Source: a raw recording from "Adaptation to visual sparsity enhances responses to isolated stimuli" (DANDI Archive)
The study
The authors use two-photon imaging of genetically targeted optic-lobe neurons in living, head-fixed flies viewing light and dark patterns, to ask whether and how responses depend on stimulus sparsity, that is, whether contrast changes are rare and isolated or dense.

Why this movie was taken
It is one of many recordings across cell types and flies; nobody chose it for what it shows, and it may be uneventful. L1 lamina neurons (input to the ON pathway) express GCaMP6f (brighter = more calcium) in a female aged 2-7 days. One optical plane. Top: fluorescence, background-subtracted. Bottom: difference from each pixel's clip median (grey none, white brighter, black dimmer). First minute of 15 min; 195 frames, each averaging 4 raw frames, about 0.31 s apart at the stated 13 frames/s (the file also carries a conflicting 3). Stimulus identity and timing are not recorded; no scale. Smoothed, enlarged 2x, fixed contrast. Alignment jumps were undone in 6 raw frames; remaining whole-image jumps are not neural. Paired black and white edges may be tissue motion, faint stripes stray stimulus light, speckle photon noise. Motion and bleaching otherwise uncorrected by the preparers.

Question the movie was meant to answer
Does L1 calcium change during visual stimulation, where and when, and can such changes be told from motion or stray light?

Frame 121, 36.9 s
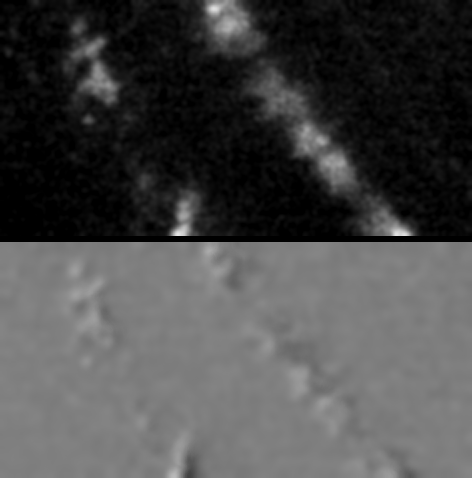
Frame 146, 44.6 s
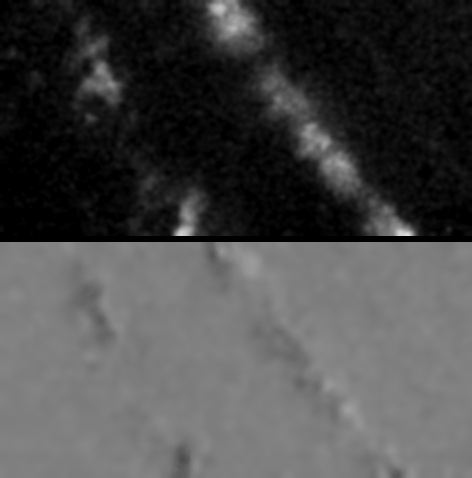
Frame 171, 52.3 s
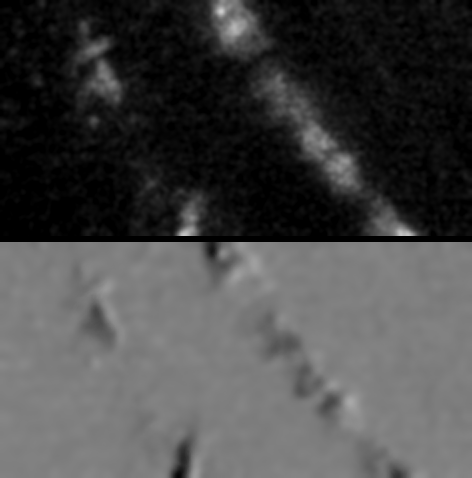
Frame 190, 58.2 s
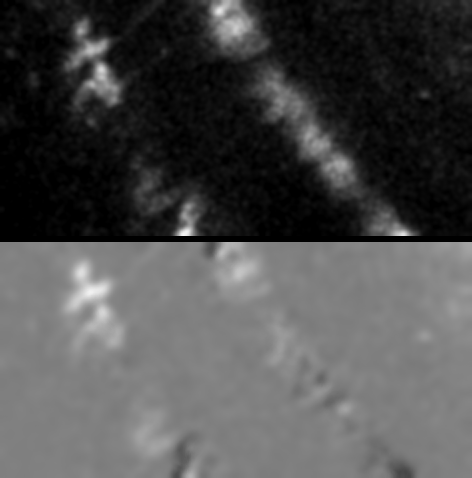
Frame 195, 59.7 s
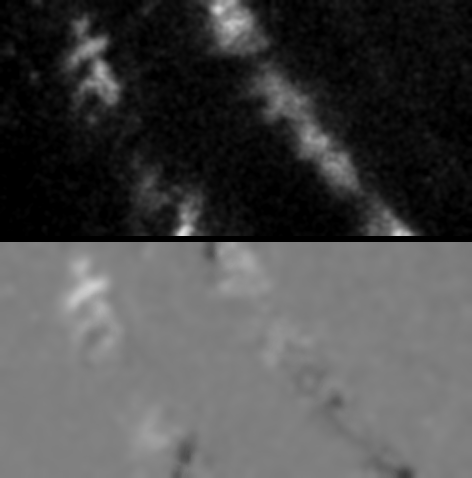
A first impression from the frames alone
Brief L1 responses travel along the row, and the last one reverses direction. By the notes, the loop leads the upper row by about one frame at 40.0-40.3 s and by about two at 46.5-47.1 s. At 56.6-57.2 s the farthest arbors lead and the loop is last. L1 is known to be retinotopic, with one cell per column, so successive activation suggests a dark edge or bar crossing the eye one way and then the other. That stimulus is inferred. The order reportedly repeats in a second fly, which argues against tilting tissue. These frames fall between the contact-sheet images, so the basis is the notes. At 0.31 s per averaged frame, speed is poorly resolved.

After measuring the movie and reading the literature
Dark-driven nerve responses sweep along fly eye map
In two of two flies steady enough to judge, neighbouring L1 nerve endings brightened one after another along the row and about ten seconds later in the reverse order, at nearly the same clock times, as expected (but not proven, because no stimulus record exists) if a dark edge or bar crossed the screen and came back.

What could not be tested comes first: there is no stimulus log and no raw-rate data, so the cause is inferred.

L1 cells carry the image into the medulla one column at a time, and their calcium rises when their point of the visual field darkens (PMC8967382). A dark edge crossing the screen should therefore light neighbouring terminals in sequence, and a return sweep should reverse it. The first reader reported this from notes; the pixels show it in 3 of 3 events of this movie.

The loop rose 1.0 frame before the top arbors near 40 s and 2.0 frames before near 46.5 s, and 1.8 frames after them near 57 s, with an intermediate arbor in between each time. It is visible by eye: loop alone at frame 152, top at 154; top at 185-186, loop at 187. Block-resampled slopes exclude zero in all three. The thicker row follows, weakly at 40 s.

A second fly, at nearly the same times, clearly repeats 2 of 3: the 46.5 s sweep and the 57 s reversal. Its 40 s slope has the same sign, but lies within that fly's scatter for flash-like rises. Its thicker row shows no clear response. The third L1 fly is dominated by tissue motion and is not counted. So the claim covers two flies and the patchy row, not L1 cells in general.

Could the processing have made this? Averaging four raw frames blurs onsets to 0.31 s but cannot reverse an order; row-by-row scanning takes at most one raw frame (0.077 s, a quarter of an averaged frame) and always has the same sign. Smoothing mixes near neighbours and would reduce lags. The same clip's flash-like rises have slopes of at most 0.13 frames per 100 px in the main movie. Removing image shifts by regression left all slopes nearly unchanged in both flies. Motion out of the plane was not measured. One minute of a 15 min recording was seen, so how often sweeps recur is unknown.

Other measurements that limit the reading: quiet windows sometimes give steep slopes from a few noisy patches; second-fly upper arbors correlate modestly with shift; no light-edge dips were found; and the 27 s event has no resolved order, so my earlier four-direction suggestion is withdrawn.

The best explanation, at about 0.9, is a dark edge or bar sweeping one way and back. Successive local flashes are the main remaining rival. The biology is ordinary: retinotopy and the L1 darkening response are established, and moving edges are a routine first stimulus elsewhere (PMC13211874). The value is practical, as a map check and partial stimulus clock for a recording that carries none.

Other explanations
1. Tissue motion or tilt: for, the third fly is motion-locked and second-fly upper arbors correlate with shift (0.32, 0.44); against, slopes survive shift regression in both flies, amplitudes exceed 100% in the main movie, and quiet main frames with |dx| 2.3-3.3 px reach only +0.22. Out-of-plane motion is not measured. About 0.03.
2. Fixed latency differences between columns responding to a full-field change: against, order reverses and main-movie flash slopes are at most 0.13. About 0.01.
3. Successive local flashes or sparse spots that happen to fall in order: for, the study uses sparse stimuli and no log exists; against, graded P3 timing and reversal in both flies. About 0.05.
4. Stray stimulus light: against, the signal is confined to arbors and the right-edge patch peaks at different frames; that patch's origin is unknown. About 0.01.
5. Spontaneous travelling activity: against, nearly the same times in two flies. Under 0.01.

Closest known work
Nearest opened: PMC8967382 (passages read). Same: L1, GCaMP6f, two-photon, axon terminals in M1, responses to moving ON edges and positive transients to luminance decrements. Different: the passages read do not treat the order of activation along the row. What is left as new is only that order in an unlabelled archive recording, not a biological principle.
PMC13211874 (passages read): ON and OFF edges in four directions used as a routine first stimulus to select T4/T5 ROIs; different cells and laboratory.
PMC7485980 (passages read): states that L1 and L2 respond alike to luminance changes, and cites Reiff et al. 2010 on retinotopic input to motion detection. Reiff et al. was not opened (title search failed); by title it may be nearer, which is a lead only.

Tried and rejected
Light-edge dips: none beyond 4 sd in the mean patch trace, frames 92-184, either fly. Four-direction reading from the 27 s event: withdrawn, slope CIs include zero. Patch bootstrap of a check: replaced by a block bootstrap. rec_16123914 as third replicate: motion-dominated. T4/T5 movie as protocol check: event times differ. Second fly's thicker row: no clear event response. Searches found no open paper plotting activation order along L1 terminals; the source paper was not found.

